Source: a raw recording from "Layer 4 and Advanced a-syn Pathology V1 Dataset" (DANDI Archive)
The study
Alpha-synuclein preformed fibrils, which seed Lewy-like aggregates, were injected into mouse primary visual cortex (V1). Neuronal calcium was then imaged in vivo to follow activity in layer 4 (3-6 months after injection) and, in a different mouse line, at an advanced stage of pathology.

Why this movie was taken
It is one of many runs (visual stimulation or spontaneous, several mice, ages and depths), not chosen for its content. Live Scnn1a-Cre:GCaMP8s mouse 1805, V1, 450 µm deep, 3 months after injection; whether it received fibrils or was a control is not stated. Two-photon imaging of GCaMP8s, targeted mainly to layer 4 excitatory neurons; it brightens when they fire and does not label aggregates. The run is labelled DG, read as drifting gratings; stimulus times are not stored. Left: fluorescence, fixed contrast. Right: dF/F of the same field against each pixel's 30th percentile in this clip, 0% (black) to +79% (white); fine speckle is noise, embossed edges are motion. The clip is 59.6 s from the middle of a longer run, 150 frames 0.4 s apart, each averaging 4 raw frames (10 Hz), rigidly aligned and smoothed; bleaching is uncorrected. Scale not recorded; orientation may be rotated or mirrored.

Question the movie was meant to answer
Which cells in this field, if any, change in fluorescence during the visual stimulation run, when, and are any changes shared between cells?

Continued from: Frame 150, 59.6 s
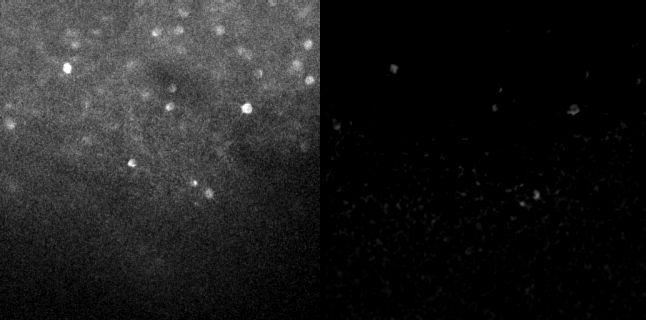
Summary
These V1 neurons, mainly layer 4 excitatory cells, combine visual input from the thalamus with recurrent and inhibitory input. Their spikes let in calcium, which brightens GCaMP8s until it is cleared. Somatic activity is sparse and staggered: about 14 of some 69 visible somata show a transient well above the background, and rarely more than five at once. The brightest soma is active at 0.4 to 3 s, about 4.4 to 6 s, very strongly at 45.2 to 47.6 s, and again at 54 and 58.8 s. The neuron bordering the outer dark gap fires eight clear bursts, around 8.8, 21.6, 25.2, 29.2, 40.4, 48.4, 53.2 and 56.0 s, with smaller rises near 6, 16.4 and 32.8 s. One upper neuron has a long spell, 14.8 to 23 s. The central-gap soma bursts at 7.2, 35.6 to 36.0 and 52.0 s. Beneath this, the neuropil brightens and dims across the whole field on a 4.0 s cycle.

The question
The movie answers much of it. A few neurons clearly change, at the times above, along with both pair cells and some edge somata. Sharing between somata is real but loose. The gap-border neuron is best matched by the small soma toward the pair and one field-edge soma (correlations near 0.55 after removing the field-wide signal, above every time-shifted comparison), although one of its dendrites may run near that small soma. The brightest soma is matched by another edge soma (0.66). The smaller pair cell joins the gap-border neuron near 6, 16, 22, 25, 32.8 and 48.4 s, lags it at 41.6 s and slightly leads it at 52.4 s, but not at 29 or 56 s; this link is weaker (0.24). The most widely shared change is in the neuropil. Without stimulus times, tuning and drive of single cells cannot be assigned.

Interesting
First, the neuropil cycle. It has a period of 4.0 s with a 2 s component, an average swing of about 12% from trough to peak, and the same phase in both halves of the clip. The same test finds 4 s structure in the three other grating runs examined, strongly in one, and not in two spontaneous runs. The haze scales with local fluorescence, so a constant light leak from a screen does not explain it, and the cells do not move sideways with it. Neuropil responses to gratings elsewhere in V1 are reliable and coherent across the field [PMC5519560], so a stimulus-timed drive is the best reading. Confidence is moderate to high for the rhythm, moderate for its cause: stimulus-locked eye or body movement, or a tiny change in depth, remain possible. Stimulus logs and a calcium-insensitive label would test it.

Second, processes near the gap-border soma light early in strong bursts and fade while the soma still looks full (8.4 to 9.2 s, 28.8 to 30.0 s, 40.4 to 41.2 s). They are probably dendrites. Faster dendritic clearance is possible, but the soma is at the top of the dF/F scale and may already be falling, so confidence is low. Unclipped traces from the raw recording would settle it.

Third, the upper neuron stays active for about 8 s, then returns only weakly, at 32 to 34 and 36 to 38.8 s. Repeated preferred stimuli, a change in arousal or abnormal excitability could explain this. The spell itself is fairly certain, its cause is not. Pupil and running records, repeated stimuli, and comparison of fibril-injected with control mice would help.

